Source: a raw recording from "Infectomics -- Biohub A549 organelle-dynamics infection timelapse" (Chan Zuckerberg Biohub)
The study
The archive images live A549 human lung adenocarcinoma cells carrying fluorescent organelle reporters over time on the Mantis label-free and light-sheet microscope, uninfected or infected with Zika or Dengue virus. With this marker, uninfected and Zika (MOI 5) fields were filmed.

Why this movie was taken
It is one of eight Zika fields (MOI 5), from well C2; it was not chosen for what it shows and may be uneventful. Top panel: fluorescence, green = G3BP1 (a cytosolic protein that gathers in stress granules), magenta = mCherry viral infection sensor. From general knowledge, not the record, such sensors are anchored in the endoplasmic reticulum and move into the nucleus once cut by the viral protease. Bottom panel: label-free phase of the same field, one plane. 100 frames, 10 min apart, 15 h to 31.5 h after infection (taking the archive's hours post perturbation as the first frame); 0.189 µm per pixel. Fluorescence is a projection that may not span the whole cell depth, shown with gamma 0.7 and fixed contrast; the brightest parts can saturate. Bleaching, drift and focus are uncorrected. Other fields of this well may overlap.

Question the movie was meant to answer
Do the distribution of G3BP1, the sensor signal and cell shape change over this period of infection, and if so when and in which cells?

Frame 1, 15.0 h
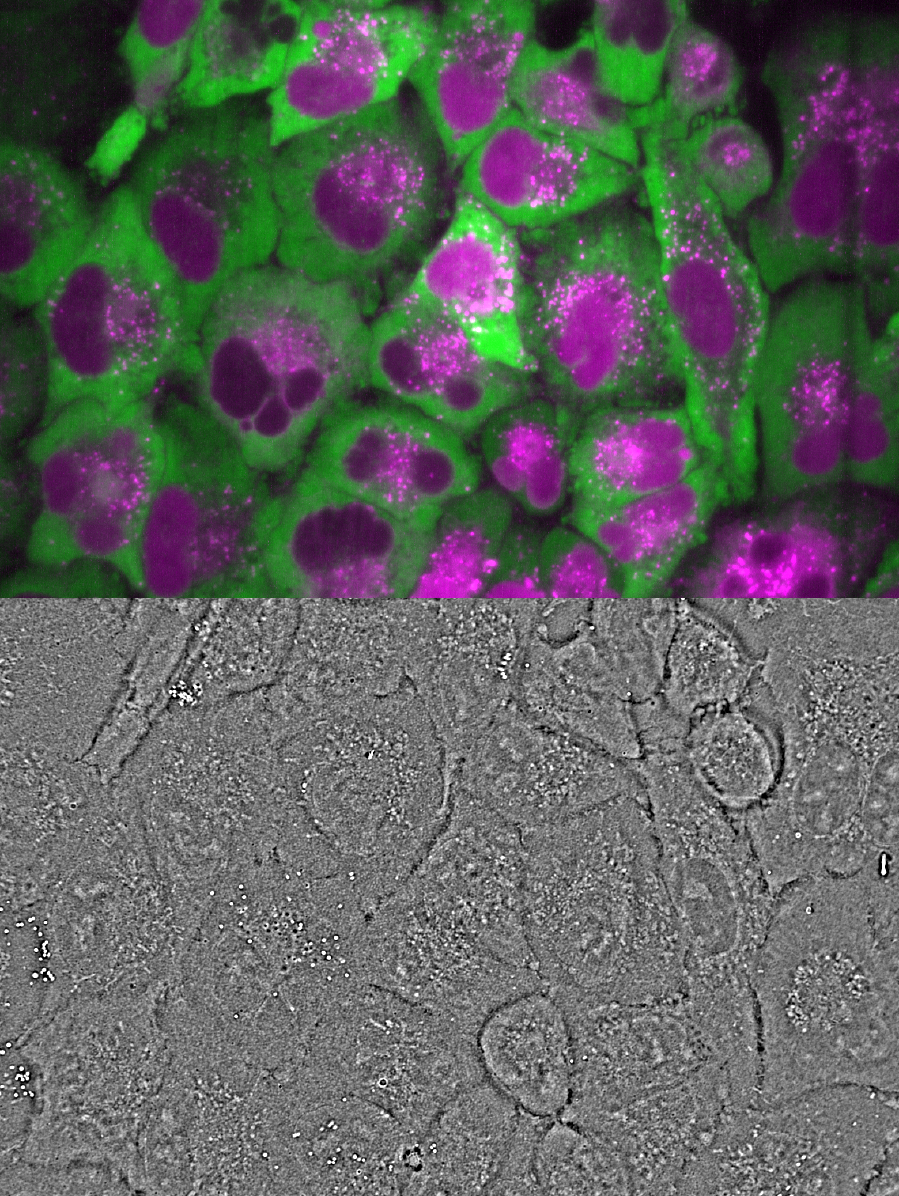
These A549 lung epithelial cells form a nearly confluent sheet, 15 h after exposure to Zika virus. Zika's RNA genome is translated and copied on remodelled ER membranes, and the viral protease NS2B-3 cuts the polyprotein there. In a published reporter of this kind, that protease frees an ER-tethered fluorescent protein, which then enters the nucleus [PMC5850402]. G3BP1 is an RNA-binding protein that normally stays dissolved in the cytosol; when translation stalls, it condenses with mRNA into stress granules. In other studies, Zika limits these granules and G3BP1 supports its replication [PMC6613768], so the movie asks whether G3BP1 condenses as infection proceeds.

For now G3BP1 is diffuse and largely excluded from nuclei, with no clear stress granules, although expression varies widely between cells. The sensor already fills many nuclei but is faint in others, including the multilobed ones left of centre. Uninfected fields of this experiment keep every measured nucleus dimmer than its surrounding cytoplasm, so the filled nuclei very probably report protease activity, already uneven between cells. The bright juxtanuclear puncta also occur in uninfected cells and may be sensor in ER-derived or lysosomal compartments. Lobed and indented nuclei are common there too, so they look like a trait of this cancer line rather than crowding by viral membranes. Most cells remain spread, with a few compact, phase-outlined cells that may be rounding or loosely attached.

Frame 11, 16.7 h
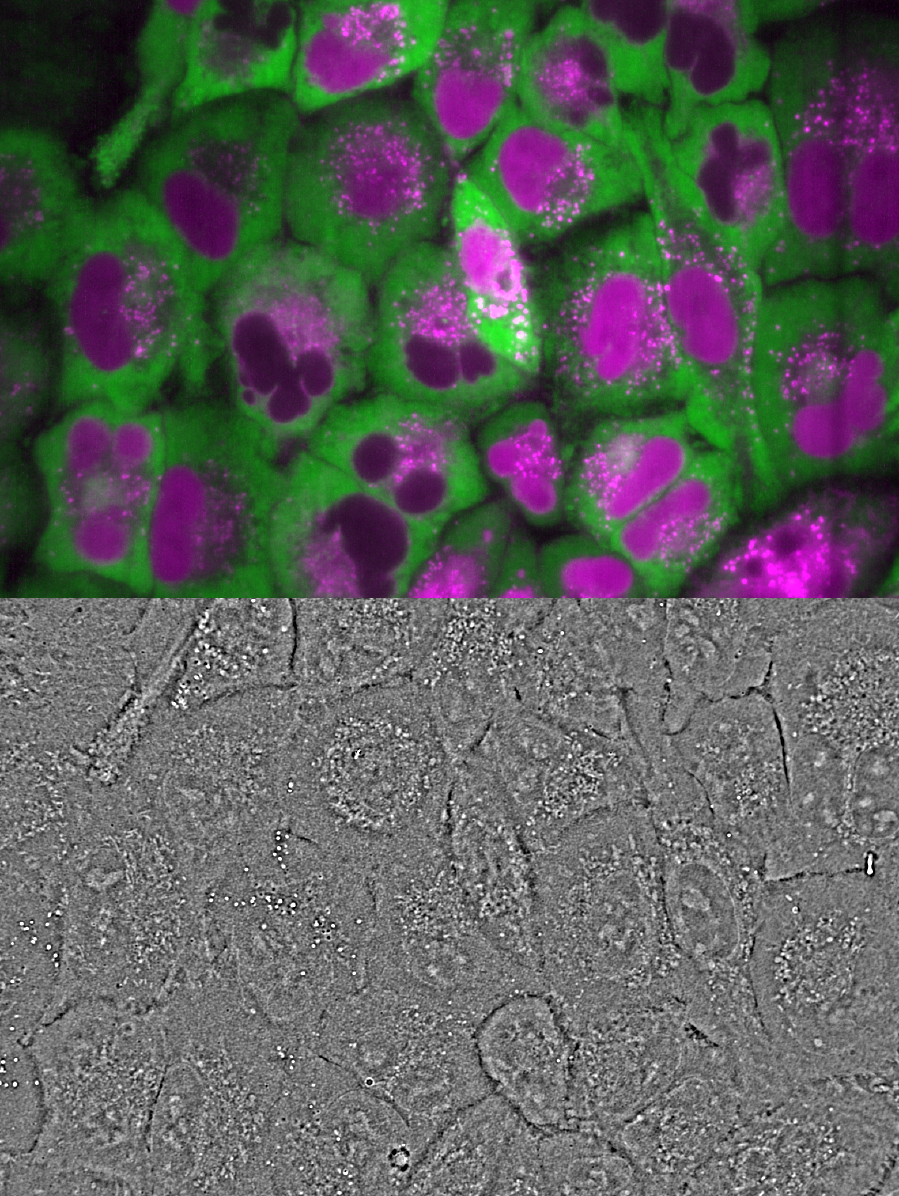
Two compact cells at the upper right edge flatten back into the sheet, so they were re-attaching rather than rounding up to die. They are adjacent and similar in size, and most of the flattening occurs within about half an hour, so they are probably daughters of a division just before filming. Their nuclei emerge sensor-poor and become strongly lobed as they expand, so faulty nuclear reassembly after mitosis could be one source of the lobing common in this line. Their dark nuclei may mean little cleavage so far, or cleaved sensor not yet re-imported.

The brightest G3BP1 cell, near the centre, narrows from a wedge to a spindle while a sensor-poor cavity appears beside or over its nucleus. This may be a vacuole and early cell stress, but near-saturated signal obscures any G3BP1 condensation there.

Elsewhere G3BP1 remains dissolved, without convincing stress granules. Sensor-filled nuclei stay filled and dark ones mostly stay dark. Somewhat clearer nuclear signal in a few cells could reflect focus, so no new protease activation is established.

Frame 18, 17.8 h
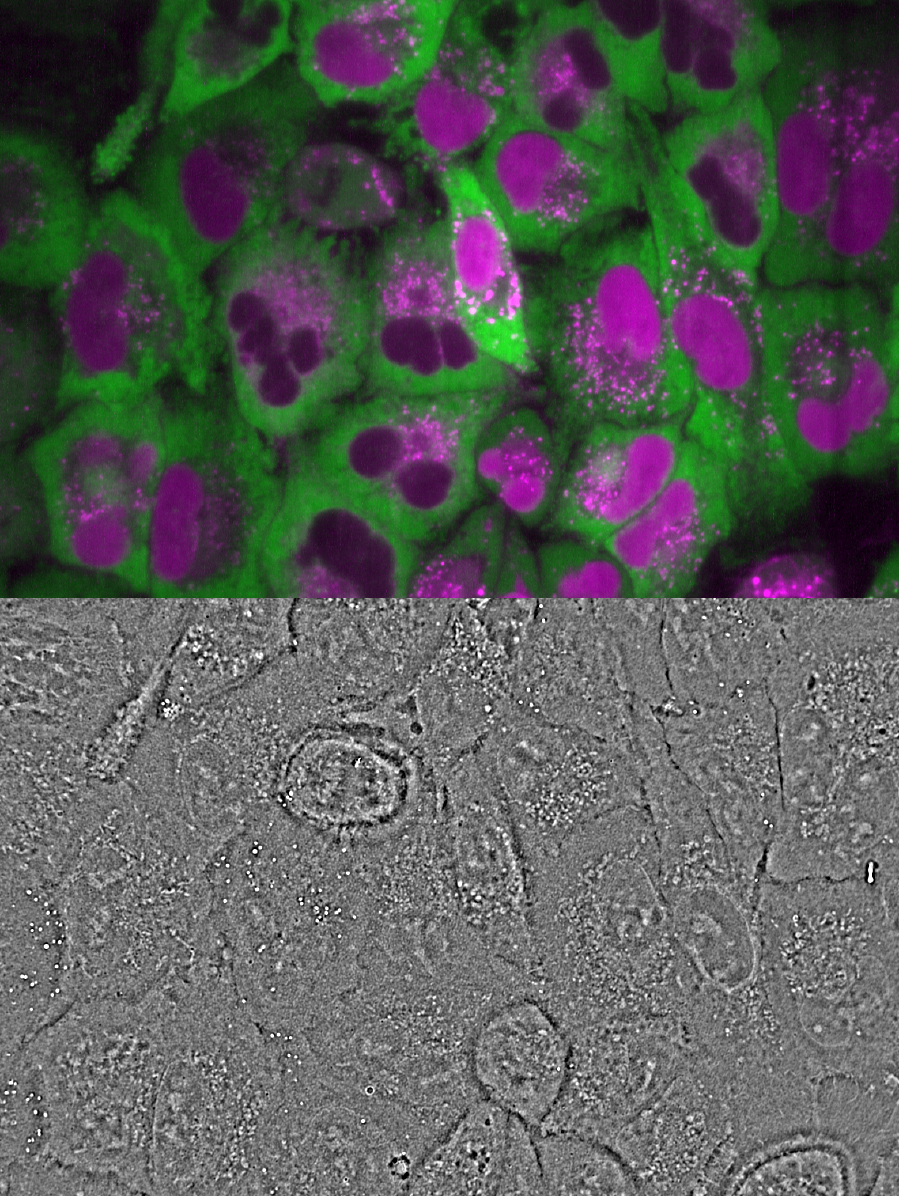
The A549 cell left of the bright G3BP1 cell enters mitosis, so Zika exposure has not stopped division here. It is still spread until about 17.0 h, rounds up over the next half hour, lines up a probable metaphase plate at 17.7 h and by 17.8 h elongates with what look like two separating chromosome sets. Its nuclear sensor signal gives way to a dim, mixed cytoplasm with puncta toward the periphery, as expected once the nuclear envelope breaks down. Its daughters will test whether sensor is promptly re-imported or their nuclei stay dark, like the earlier pair.

At the lower right corner, the vacuolated cell with coarse, very bright sensor clumps retracts abruptly after 17.7 h, exposing a gap. This could be mitotic rounding or early death.

The cavity in the bright G3BP1 cell disappears, leaving a smooth, sensor-filled nucleus, so my vacuole and stress reading is weakened. G3BP1 remains diffuse elsewhere, and dark nuclei stay dark, even as some lobes rearrange.

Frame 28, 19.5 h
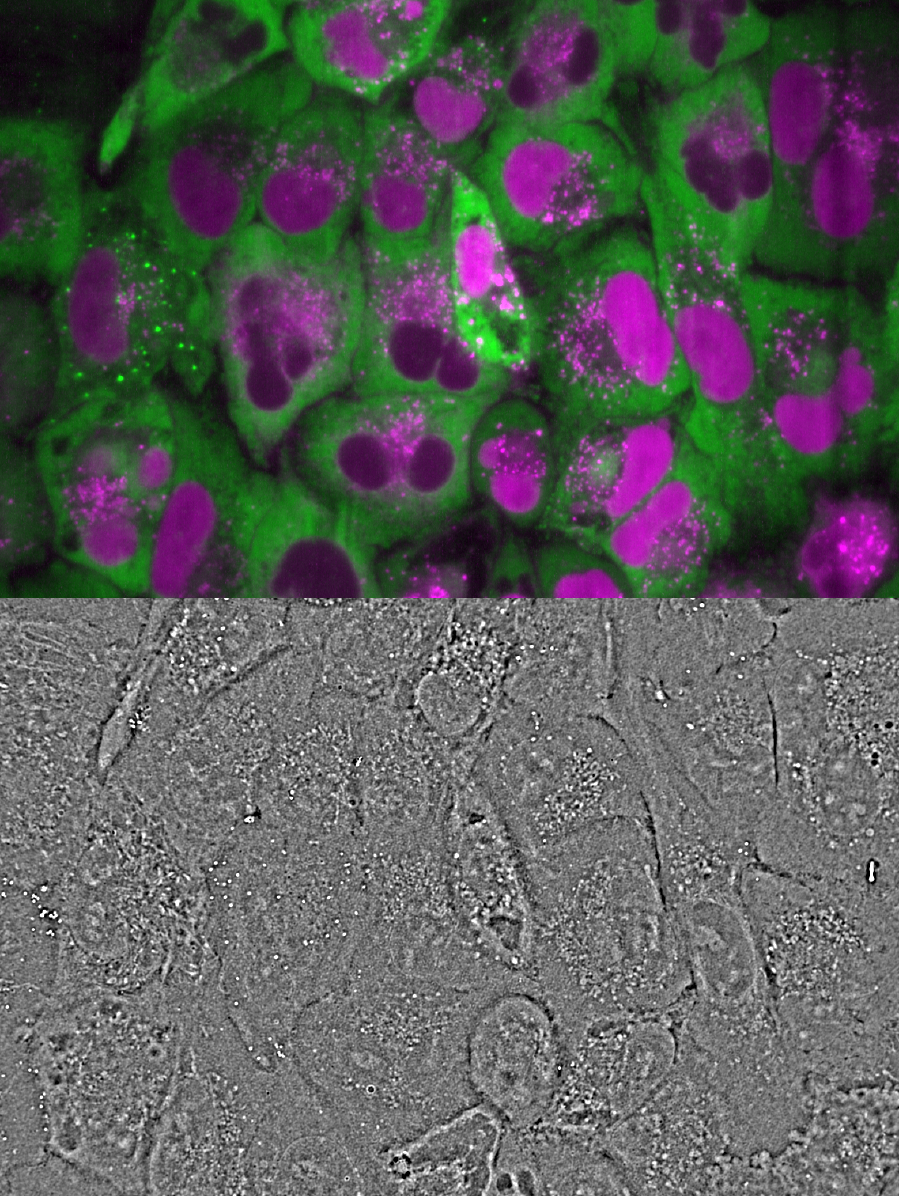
The sensor-positive A549 cell near the left edge begins condensing G3BP1, the first convincing stress-granule-like response. G3BP1 is still diffuse at 18.8 h, but one frame later, at 19.0 h, discrete foci are scattered through the cytoplasm, and they persist at 19.5 h. Such a switch within about 10 min fits cooperative condensation. The foci probably gather mRNAs released by stalled translation, perhaps after PKR senses viral RNA, though another stress could do this. Phase shows coarser cytoplasmic texture there. Its sensor-filled neighbours keep G3BP1 dissolved, so nuclear sensor alone does not predict condensation.

The mitotic cell completes division. Both daughters rebuild smooth nuclei and visibly regain nuclear sensor between 18.2 and 18.7 h, while flattening rapidly. Slow re-import therefore poorly explains the earlier pair's persistent darkness; little cleaved sensor fits better, since uninfected daughters also rebuild dark nuclei.

The lower-right cell's retraction now looks like a second division. It is smoothly round at 17.8–18.0 h, appears as two blebbing bodies at 18.2 h, and by 18.5 h the larger has flattened again around a nucleus. Part of the cell lies outside the field, so this is probable rather than certain.

The bright G3BP1 cell develops cavities in its lower cytoplasm from 19.0 h, reviving possible vacuolation, and small cavities open in the lower-left cell by 19.5 h.

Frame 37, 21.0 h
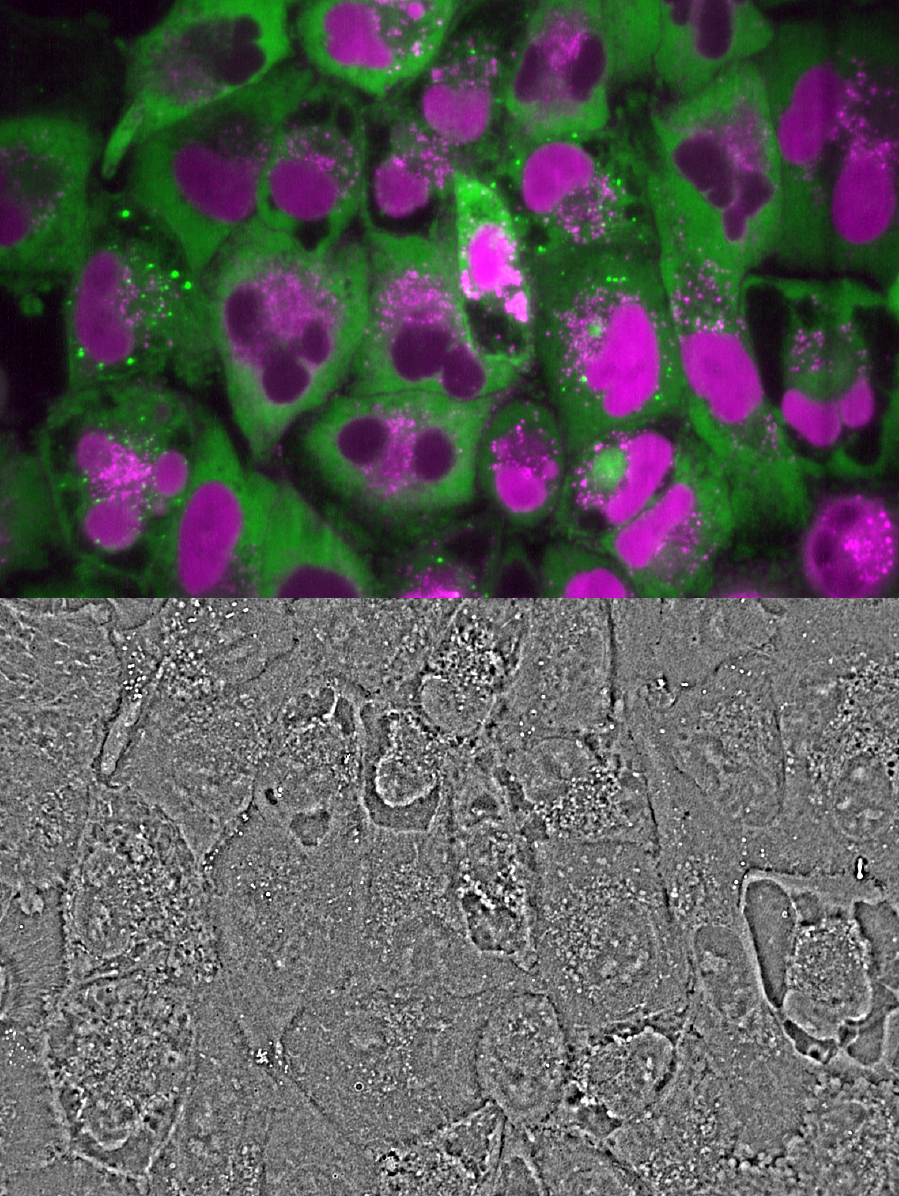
Vacuolation now spreads through several sensor-positive A549 cells. In the cell near the right edge, cavities appear at 19.7 h and by 20.3 h have enlarged and probably merged around a compact nucleus and core. These lumens exclude both G3BP1 and sensor. In other studies Zika swells the ER into such vacuoles, a paraptosis-like death [PMC6971992], but endosomal origin is possible here and no lysis is visible. In the lower-left cell, large cavities ring the core by 20.2 h; they then break into smaller, shallower spaces, but a G3BP1-poor moat remains at 21.0 h, so it has not recovered. The bright G3BP1 cell's cavity is now convincing vacuolation.

G3BP1 condenses in more cells. The cell right of the bright one has foci by 20.3 h without obvious vacuoles, whereas the lower-left cell and the cell above that first one vacuolate first and show foci by 20.5 h and 20.8–21.0 h. The two responses are therefore separable, and neither has a fixed lead. In the first responder, foci become fewer and larger, suggesting fusion.

A hazier G3BP1 patch also brightens beside the indented nucleus of the upper cell in the lower pair, and a compact one forms beside the nucleus of the cell right of the bright one from 20.7 h. In another study stress-granule proteins colocalised with Zika replication sites [PMC6613768], so these could be such sites, but no viral marker tests that. The lobed, sensor-dark cells show neither vacuoles nor clear foci.

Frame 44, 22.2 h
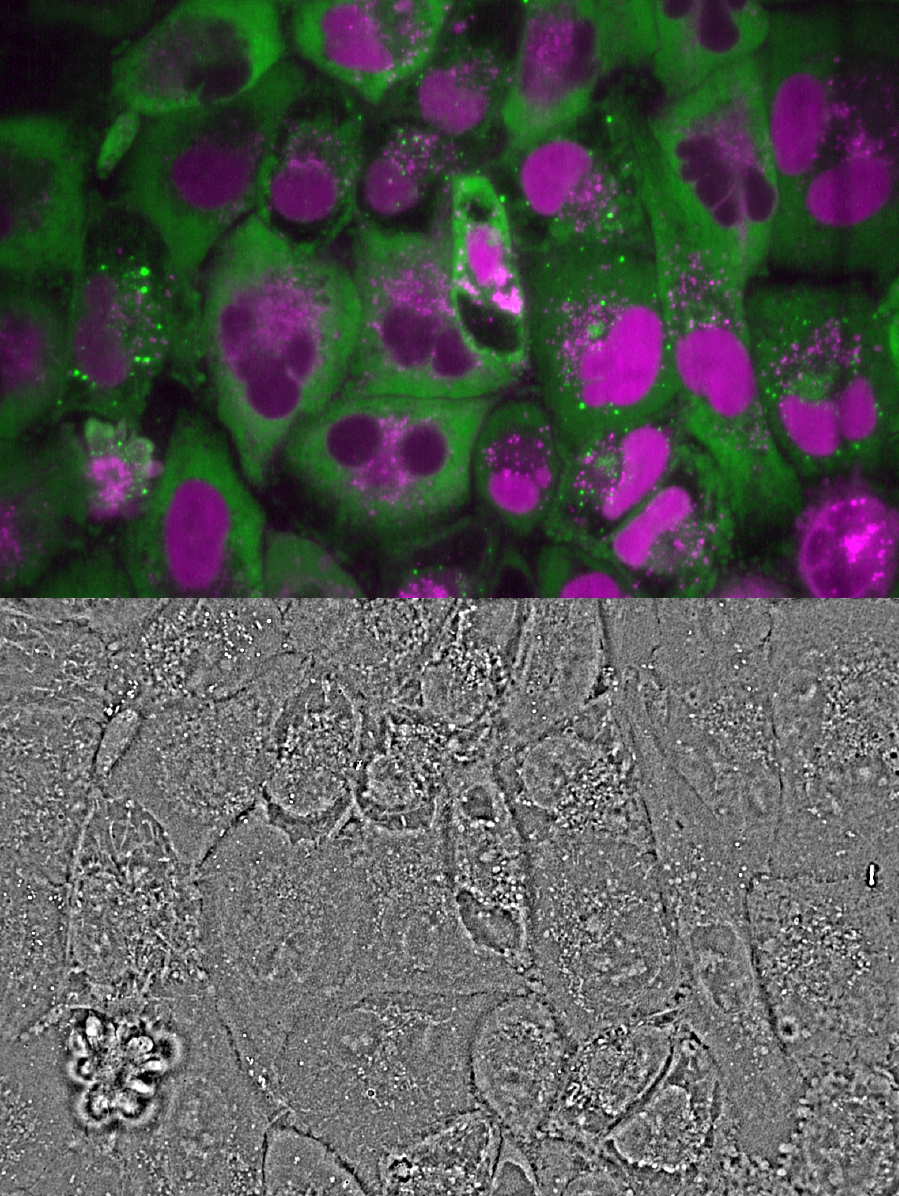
The lower-left A549 cell dies, and its death looks apoptotic. It is still spread at 21.3 h, with small G3BP1 foci and a sensor-filled nucleus whose separate lobes were present from the start, so they are not apoptotic fragments. By 21.7 h it has contracted onto thin retraction fibres, and by 22.0 h coarse blebs cover it, probably driven by actomyosin contraction. It keeps some G3BP1 and sensor, so it has not fully lysed. Stress foci and vacuolation preceded this death, but neither is shown to cause it.

The right-edge cell instead recovers: its huge lumens collapse between 21.3 and 21.7 h, and G3BP1-containing cytoplasm refills the space. This weakens my paraptosis reading; swelling can reverse, perhaps as vacuoles expel or lose fluid. G3BP1 foci appear through the refilled cytoplasm from about 21.7 h and are clear by 22.2 h, so here condensation follows the end of swelling. The bright G3BP1 cell's lower cavity persists and enlarges.

The first G3BP1 responder keeps its foci while its nuclear sensor fades, through leakage, sensor loss or defocus. The hazy G3BP1 patch in the lower pair also fades, whereas the compact one in the cell right of the bright one persists, so such assemblies differ in stability. Lobed, sensor-dark cells remain spread without clear foci.

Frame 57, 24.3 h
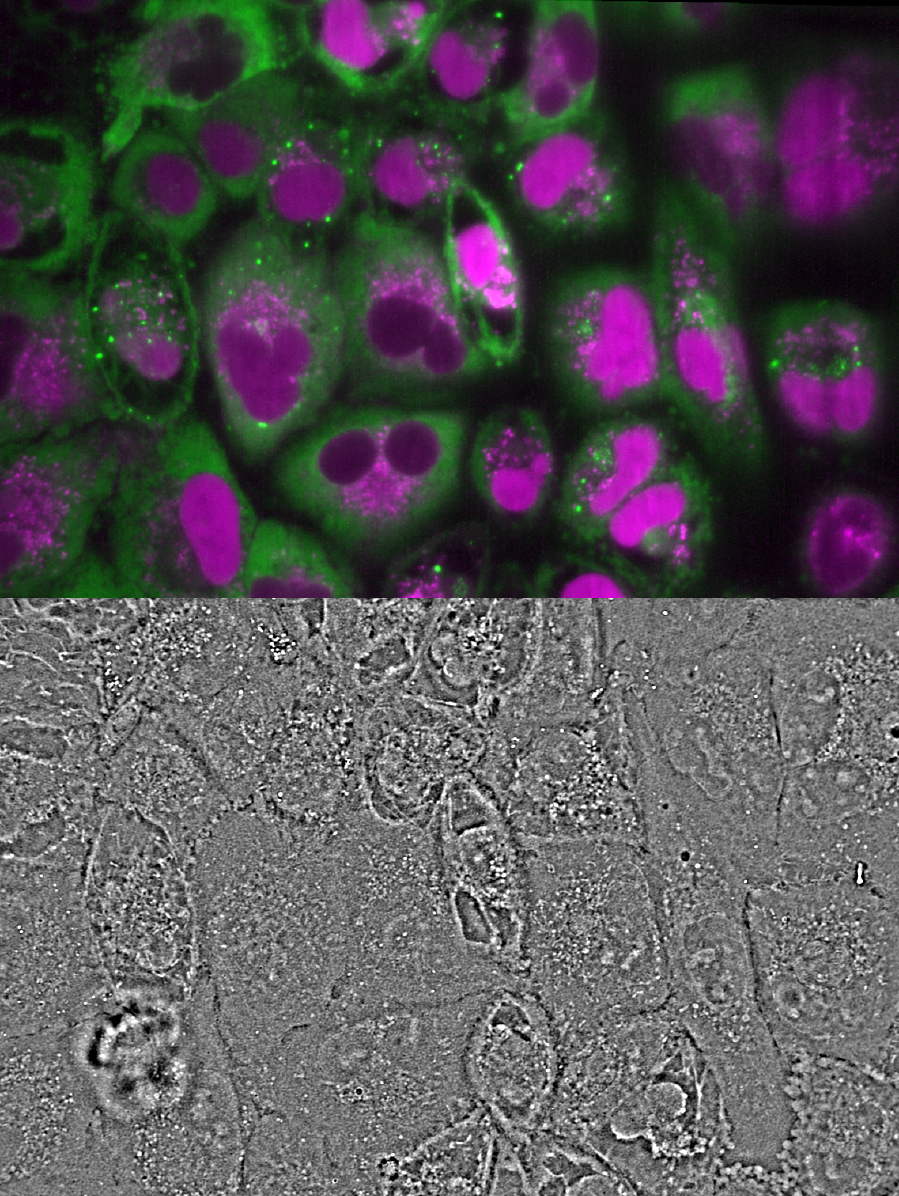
One of the lobed, sensor-dark A549 cells now joins the responders. In the lobed cell left of centre, nuclear sensor climbs from about 22 h and by 24.3 h is clearly above its starting level, so the viral protease has probably become active there. G3BP1 is diffuse at 23.3 h, but by 23.5 h many small foci fill its cytoplasm, and by 24.2 h they are fewer and larger. Sensor entry therefore begins before condensation, consistent with infection reaching a stress threshold. The two cells with the darkest nuclei still keep G3BP1 dissolved. The cell right of the bright spindle shows clearer peripheral foci by 23.3–24.0 h and retains its compact juxtanuclear G3BP1 patch.

Vacuolation widens too. A cell at the left edge opens cavities from about 23.3 h, and by 24.3 h the first G3BP1 responder has a dark space between its foci-bearing core and a thin outer rim, so condensation can also precede vacuolation. The spindle cell's cavities squeeze G3BP1 into a narrow shell.

A G3BP1-diffuse cell above the lobed cells rounds by 22.8 h, divides around 23.7 h and has two sensor-positive daughter nuclei by 24.3 h, again showing rapid re-import.

The apoptotic cell loses nearly all fluorescence after 22.5 h while its blebbed body remains, suggesting late membrane rupture or lifting from the imaged depth. The G3BP1 loss in right-hand cells at 24.3 h is probably defocus, since phase shows them still spread.

